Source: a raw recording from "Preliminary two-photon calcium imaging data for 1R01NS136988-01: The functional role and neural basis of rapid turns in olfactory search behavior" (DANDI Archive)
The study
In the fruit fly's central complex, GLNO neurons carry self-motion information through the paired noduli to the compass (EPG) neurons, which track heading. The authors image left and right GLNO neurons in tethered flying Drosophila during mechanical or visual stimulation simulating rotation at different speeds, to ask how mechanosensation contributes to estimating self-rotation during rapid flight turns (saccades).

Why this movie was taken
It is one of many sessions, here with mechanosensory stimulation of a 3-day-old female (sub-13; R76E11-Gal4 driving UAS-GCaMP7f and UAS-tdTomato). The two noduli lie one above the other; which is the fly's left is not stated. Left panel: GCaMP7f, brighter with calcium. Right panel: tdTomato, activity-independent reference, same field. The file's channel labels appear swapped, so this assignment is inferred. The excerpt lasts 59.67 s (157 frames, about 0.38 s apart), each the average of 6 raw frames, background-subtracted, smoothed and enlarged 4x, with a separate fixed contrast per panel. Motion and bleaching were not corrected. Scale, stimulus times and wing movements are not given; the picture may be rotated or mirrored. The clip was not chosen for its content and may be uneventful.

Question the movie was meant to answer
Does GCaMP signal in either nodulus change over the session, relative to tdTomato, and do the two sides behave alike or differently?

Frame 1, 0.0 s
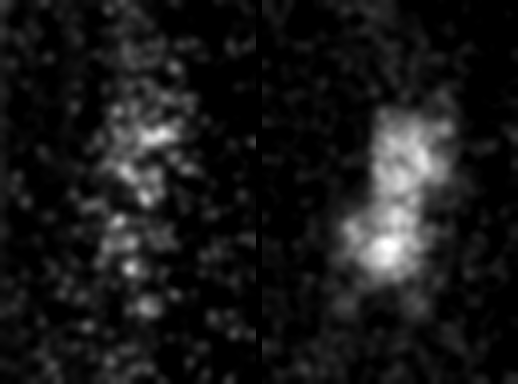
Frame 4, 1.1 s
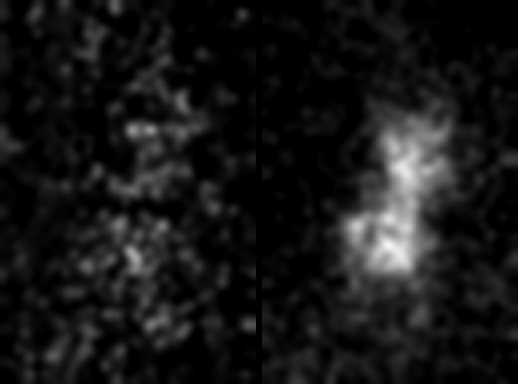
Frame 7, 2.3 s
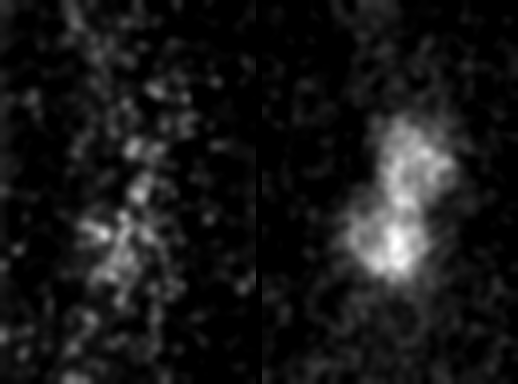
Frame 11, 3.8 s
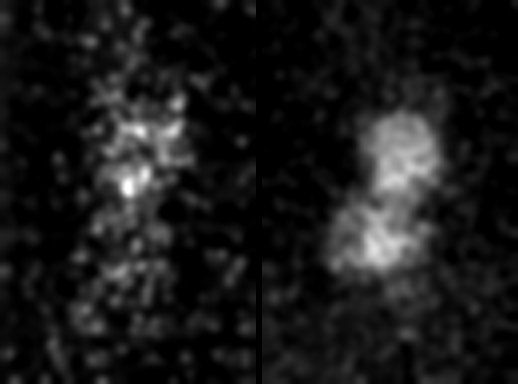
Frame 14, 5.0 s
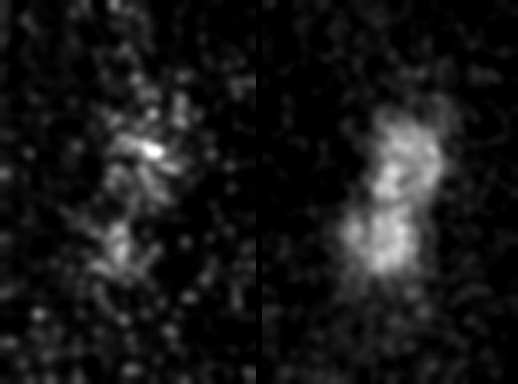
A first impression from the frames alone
The two noduli share a rhythm of about 4.8 s in near opposite phase. Seen: lower-nodulus bouts recur about every 4 to 5 s (near 2, 6, 10.5, 15, 20, 25.5, 35, 41, 44.5, 50, 54 and 59 s), with upper activity mostly filling the gaps. tdTomato changes only about a tenth while GCaMP rises two- to threefold. Known: GLNO neurons project to the nodulus on their own side and contact PEN neurons, whose left-right imbalance moves the compass. Inference: this alternation could be a periodic turn signal driven by a repeated bidirectional stimulus, rhythmic steering, or a central oscillation. The background does not predict so regular a rhythm, and earlier notes found no clear 4.8 s rhythm in five other sessions.

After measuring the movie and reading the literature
Fly turn-signal neurons alternate about every 4.8 seconds
In one flying fruit fly out of six examined, two mirror-image groups of self-motion-sensing nerve endings took turns lighting up about every 4.8 seconds over one minute; what sets this pace is untested, and a repeating stimulus is the likeliest guess.

GLNO neurons carry self-motion signals into the two noduli and give input to the PEN neurons that shift the fly's compass. What drives the pattern below cannot be tested: stimulus times, wingstroke and unstimulated flight are missing from the file.

In this one flying fly the two sides take turns: the lower nodulus brightens two- to threefold while the upper is dim, and the reverse. The average rhythm is near 4.8 s in both, 150 degrees apart. The autocorrelation of their difference is 0.44 after one period and 0.51 after seven. Folding explains 49% of variance, beyond low-order noise (p = 0.003-0.013) and shuffled dwell times (p = 0.016). The expected sign appears in 12 of 12 cycles, though the windows came from the same data.

Harder tests are less kind. Rhythm learned on the first half predicts only 4 of 7 cycles of the second (r = 0.18); the reverse gives 5 of 6 (r = 0.52). Onset intervals of 3.8-8.8 s do not beat a renewal null (p = 0.13), a 14th-order model gives p = 0.058, and choosing one session from six would raise 0.010-0.016 to 0.06-0.10. A strict clock is therefore not shown.

Processing did not make it. The 4.8 s peak survives without alignment, detrending or division by tdTomato and with every second frame; the six-frame average passes only 5-9% of possible aliases. The rhythmic part is 33-42% of the mean in GCaMP and under 5% in tdTomato. The clip is an excerpt, so persistence is unknown.

Alternation is present in all five other sessions (r = -0.30 to -0.65), but the 4.8 s alternation is in none. Adding one of similar strength to them was usually detected in four; sub-04 was insensitive below amplitude 0.7. Sub-04 has a 4.7-4.75 s rhythm in the sum of the sides, not secure in a scanned test; sub-16 alternates at 12.2 s, and the other visual fly does not.

I infer that a repeated stimulus favouring each side in turn is the likeliest cause (55-60%). The fly's own steering (25%), a central oscillator (7%) and chance (8%) remain. The absence from three other mechanosensory sessions counts against the stimulus.

The nearest paper I opened, PMC5440168, shows PEN activity 'flip-flopping' between noduli during walking turns. What is left as new is a fairly regular period in GLNO neurons, in one of six flies, with cause unknown. My search covered open-access papers only.

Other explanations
1. Rhythmic steering or roughly regular saccades by the fly. FOR: onset intervals 3.8-8.8 s do not beat a renewal null (p = 0.13); forward prediction failed; 5 of 5 other flies alternate without this period. AGAINST: undecayed autocorrelation. About 25%.
2. A central left-right oscillator. FOR: near opposite phase; AR(14) p = 0.058. AGAINST: 0 of 5 other sessions. About 7%.
3. Chance peak in irregular alternation, chosen from six sessions. FOR: uncorrected p-values, failed forward prediction. AGAINST: same peak in every processing variant and AR(1)/AR(3) p = 0.003. About 8%.
4. Brain motion, focus or tilt. AGAINST: tdTomato changes a tenth as much, the sides are uncorrelated in tdTomato (r about 0.02-0.04), image shifts carry 6% of power there. FOR: shift correlates with the difference at r = -0.33. Below 3%.
5. Made by excerpting or averaging. The 6-frame mean passes only 5-9% of the frequencies that would alias to 4.8 s, and a slower GCaMP signal at 2.4-2.8 Hz would have to be modulated beyond 100% to leave 33-42%. The excerpt is 12 cycles of a longer session, so whether the rhythm persists is unknown. Below 1%.

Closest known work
Nearest: PMC5440168 (Turner-Evans et al. 2017, opened). PEN calcium in the paired noduli 'flip-flops' with turns, and the right-left difference follows angular velocity (R = 0.65, 10 flies; the Figure 2C caption indicates a plot). Same: mirror-opposed, alternating noduli. Differs: PEN not GLNO, walking in the dark not flight, no regular rhythm in the passages read. Left as new: a regular period in GLNO, in one fly.
PMC9477501 (Hulse et al. 2021, opened): GLNO gives input to PEN; anatomy only.
PMC13641763 (opened): model of ant scanning with lateral accessory lobe left-right oscillators; other species and neuropil.
PMC6283239, PMC7793622, PMC10175609: seen in searches only, not opened.

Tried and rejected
Motion, background and crosstalk as the source: rejected; crosstalk probably explains the small tdTomato ripple. Aliasing by frame averaging, and dependence on detrending, alignment, ROI or division: rejected. Shared stimulus sequence by cross-correlation: main against each of five p = 0.17-0.97; two of fifteen pairs below 0.05, neither with main, uncorrected. 4.8 s in sum or switching rate of other sessions: only sub-04, not secure. A shared 12.3 s visual clock: sub-16 only. The strict claim of a fixed clock: weakened by failed forward prediction. Plain phase-shuffled traces were not used for the main test, as they keep the spectral peak. Checks gave no output.

